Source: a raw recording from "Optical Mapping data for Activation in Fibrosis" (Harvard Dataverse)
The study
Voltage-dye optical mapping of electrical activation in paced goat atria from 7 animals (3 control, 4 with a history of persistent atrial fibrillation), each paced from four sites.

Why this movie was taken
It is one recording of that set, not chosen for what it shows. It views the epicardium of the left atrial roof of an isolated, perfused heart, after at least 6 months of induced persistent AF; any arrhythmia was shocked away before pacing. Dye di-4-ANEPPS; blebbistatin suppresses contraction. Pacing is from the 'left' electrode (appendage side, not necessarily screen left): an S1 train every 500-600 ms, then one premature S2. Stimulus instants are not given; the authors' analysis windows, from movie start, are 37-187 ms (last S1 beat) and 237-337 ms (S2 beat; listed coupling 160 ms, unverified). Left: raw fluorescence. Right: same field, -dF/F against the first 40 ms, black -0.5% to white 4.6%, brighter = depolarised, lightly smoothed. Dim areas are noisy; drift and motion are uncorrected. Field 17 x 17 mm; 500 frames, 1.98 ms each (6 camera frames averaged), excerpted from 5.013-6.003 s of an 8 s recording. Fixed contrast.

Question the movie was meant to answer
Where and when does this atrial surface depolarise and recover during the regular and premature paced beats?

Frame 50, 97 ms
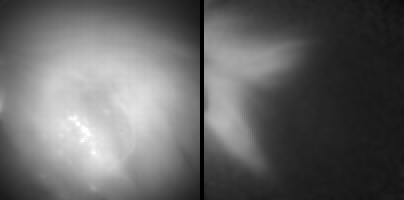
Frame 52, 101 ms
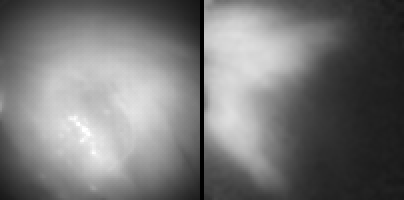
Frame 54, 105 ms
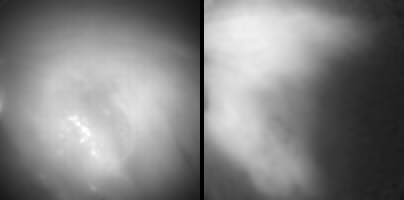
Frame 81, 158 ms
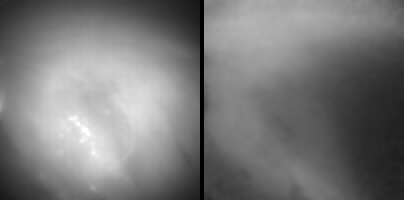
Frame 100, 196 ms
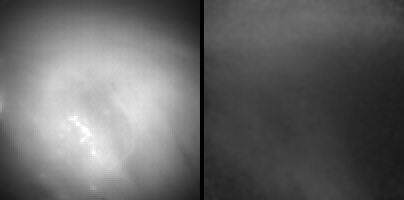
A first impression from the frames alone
The wedge seems to respond on every other wave (local 2:1 pattern). Frames: the wedge depolarises clearly with S1 (105-113 ms), weakly with S2 (281 ms), more with the third wave (422-451 ms), weakly with the fourth (564-592 ms), more with the fifth (705-733 ms), little in the sixth wave's first pass (818 ms), and again, only as a strip-like spur, with the seventh (931 ms). The notes call this failure intermittent, but in order it is strong-weak-strong-weak. The strong responses lie roughly 310, 280 and 225 ms apart while the limbs fire at about 105-160 ms. Inference: the wedge has a longer effective refractory period or a lower safety factor than the limbs feeding it, so a failed beat lets it recover for the next. A local 2:1 zone between 1:1 strands would create a lasting excitability gradient of the kind known to favour re-entry. Caveats: few cycles, the seventh response is partial, and a late sixth front reached the strip beside the lower limb.

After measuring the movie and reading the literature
Atrial strip may skip alternate beats
In one movie of a goat atrium that had long been in atrial fibrillation, a narrow strip of muscle gave strong and weak signals on alternate waves of a rapid run after an early paced beat, most likely because it failed to fire on the weak waves.

What could not be tested comes first. The excerpt holds one run of seven waves, the rest of the 8 s recording is not available, and none of the five other movies contains a rapid run. Nothing here measures the depth of the tissue or its excitability.

A premature beat was followed by waves entering from the left at intervals shortening steadily from 166 to 101 ms. In a strip beside the lower limb the signal alternated over 5 of 5 waves: 86, 33, 55, 28, 47, while the feeding tissue fell nearly smoothly, 195, 142, 141, 135, 109. The alternation is real and motion does not explain it. It is in 414 of 416 strip pixels but also in 528 pixels elsewhere, including the lower-limb end, so the zone is neither the whole wedge nor the strip alone.

Does the strip fail, or only respond less? Two measurements favour failure. At rows 60-75 the strip lagged its neighbour on strong beats and lost that lag on weak beats in 36 of 36 patches; at the core the lag was 3-4 ms against +0.5 and -1.0 ms. The spatial profile has a hump in waves 1, 3 and 5 and none in 2 and 4.

Several results count against a confident answer. At rows 80-85 only 12 of 18 patches lost the lag. Subtracting surrounding traces separated strong from weak beats in 300 of 300 source sets, but a limb control passed in 157 of 300, and an injected response equal in both weak beats went unnoticed. All of this rests on two weak local beats. Wave 6 failed widely on its first pass, so it does not test the strip; wave 7 filled the strip while the outer lower limb stayed quiet.

I put local 2:1 failure at the surface of the mid-strip at about 65%. Scatter and depth-averaging supply part of the weak-beat signal, and a deeper alternating layer is the main rival: microelectrodes showed one under the same optical sign in ischaemic rabbit ventricle. Long refractoriness as the cause is untested; the optical action potential there is only modestly longer than the limbs'. A tongue stripe alternating in opposite phase means that altered input may contribute. No role in re-entry was tested.

The source paper analyses S1 and S2 only and does not report this. The kind is known: the nearest opened paper, PMC3630331, calls it Gaskell alternans and cites equine atria. What remains new is the setting, in one goat and one run.

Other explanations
Exclusive alternatives:
1. Graded amplitude alternans, every beat exciting the strip: about 15%. For: a small response would hide under scatter; the subtraction test is blind to an equal response in both weak beats; rows 80-85 keep a lag on weak beats. Against: lost lag at rows 60-75 and missing hump.
2. Alternating failure in a deeper layer with 1:1 conduction at the surface: about 15%. For: proved by microelectrodes beneath optical amplitude alternans in ischaemic rabbit ventricle; the dye signal is depth-averaged. Against: no delayed surface upstroke on weak beats at rows 60-75.
3. Artefact of scatter, drift or late-signal summation: about 5%. For: alternation is wider than the strip (528 other pixels) and controls can pass the subtraction test. Against: the strip alternates more than its feeders; raw image shift at most about 0.16 pixel and not alternating.
Contributing, not exclusive:
4. Alternating input: a tongue stripe alternates in opposite phase and the tongue's activation order changes from wave 4 on. Not separable here.
5. Chance order of irregular failures: the pattern was picked by eye from one run with only two weak local beats; no significance claimed.

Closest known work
Nearest: PMC3630331 (opened at passages), canine right ventricle. Its discussion describes 'Gaskell alternans', a 2:1 sub-region in a 1:1 domain producing pseudo-alternans at its border, and cites an experimental case in equine atria (Fenton 2008a, not opened) and infarcted rabbit ventricle (Myles 2008, not opened). Same: the phenomenon, atrium included. Left as new: only the setting, i.e. goat left atrial roof with AF history, a few-millimetre strip, a transient run after one S2, and an opposite-phase stripe nearby.
PMC4357036 (opened at passages): ischaemic rabbit ventricle; optical amplitude alternans coinciding with intramural 2:1 block shown by microelectrodes. Same optical sign; differs in having electrical proof, ventricle, ischaemia.
PMC4935945 (opened at passages): theory of wave block at heterogeneities and alternans instability; simulation.
PMC8496790 (opened): source; S1 and S2 only.
PMC5095679, PMC4263367 (search openings only): calcium-driven alternans models of AF. PMC5874259 (search opening only): source-sink mismatch and functional block in ventricular tachycardia.

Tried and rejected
Drift: at most about 0.16 pixel, not alternating. Repeated frames: none. Alternating driving interval: none. Subtraction as proof of silent weak beats: rejected, since it fails its injection control and passes in 157 of 300 control trials. Timing as proof over the whole strip: rejected at rows 80-85 (12 of 18, spread 2-3 ms on weak beats). Exponential fits for waves 6 and 7: unusable decay lengths. Per-pixel amplitudes where wave 6 fails return zeros by rule. Replication: nothing to test.
Projection, averaging, excerpting: depth-averaging and lateral scatter (apparent decay about 3.5-4 mm) certainly create part of the weak-beat signal and widen the zone, and could hide a deep or small response. Averaging six frames to 1.98 ms makes the key 3-4 ms lag about two frames; extra smoothing did not change it. Fixed contrast and the 1 s excerpt cannot create alternation but limit it to one run.

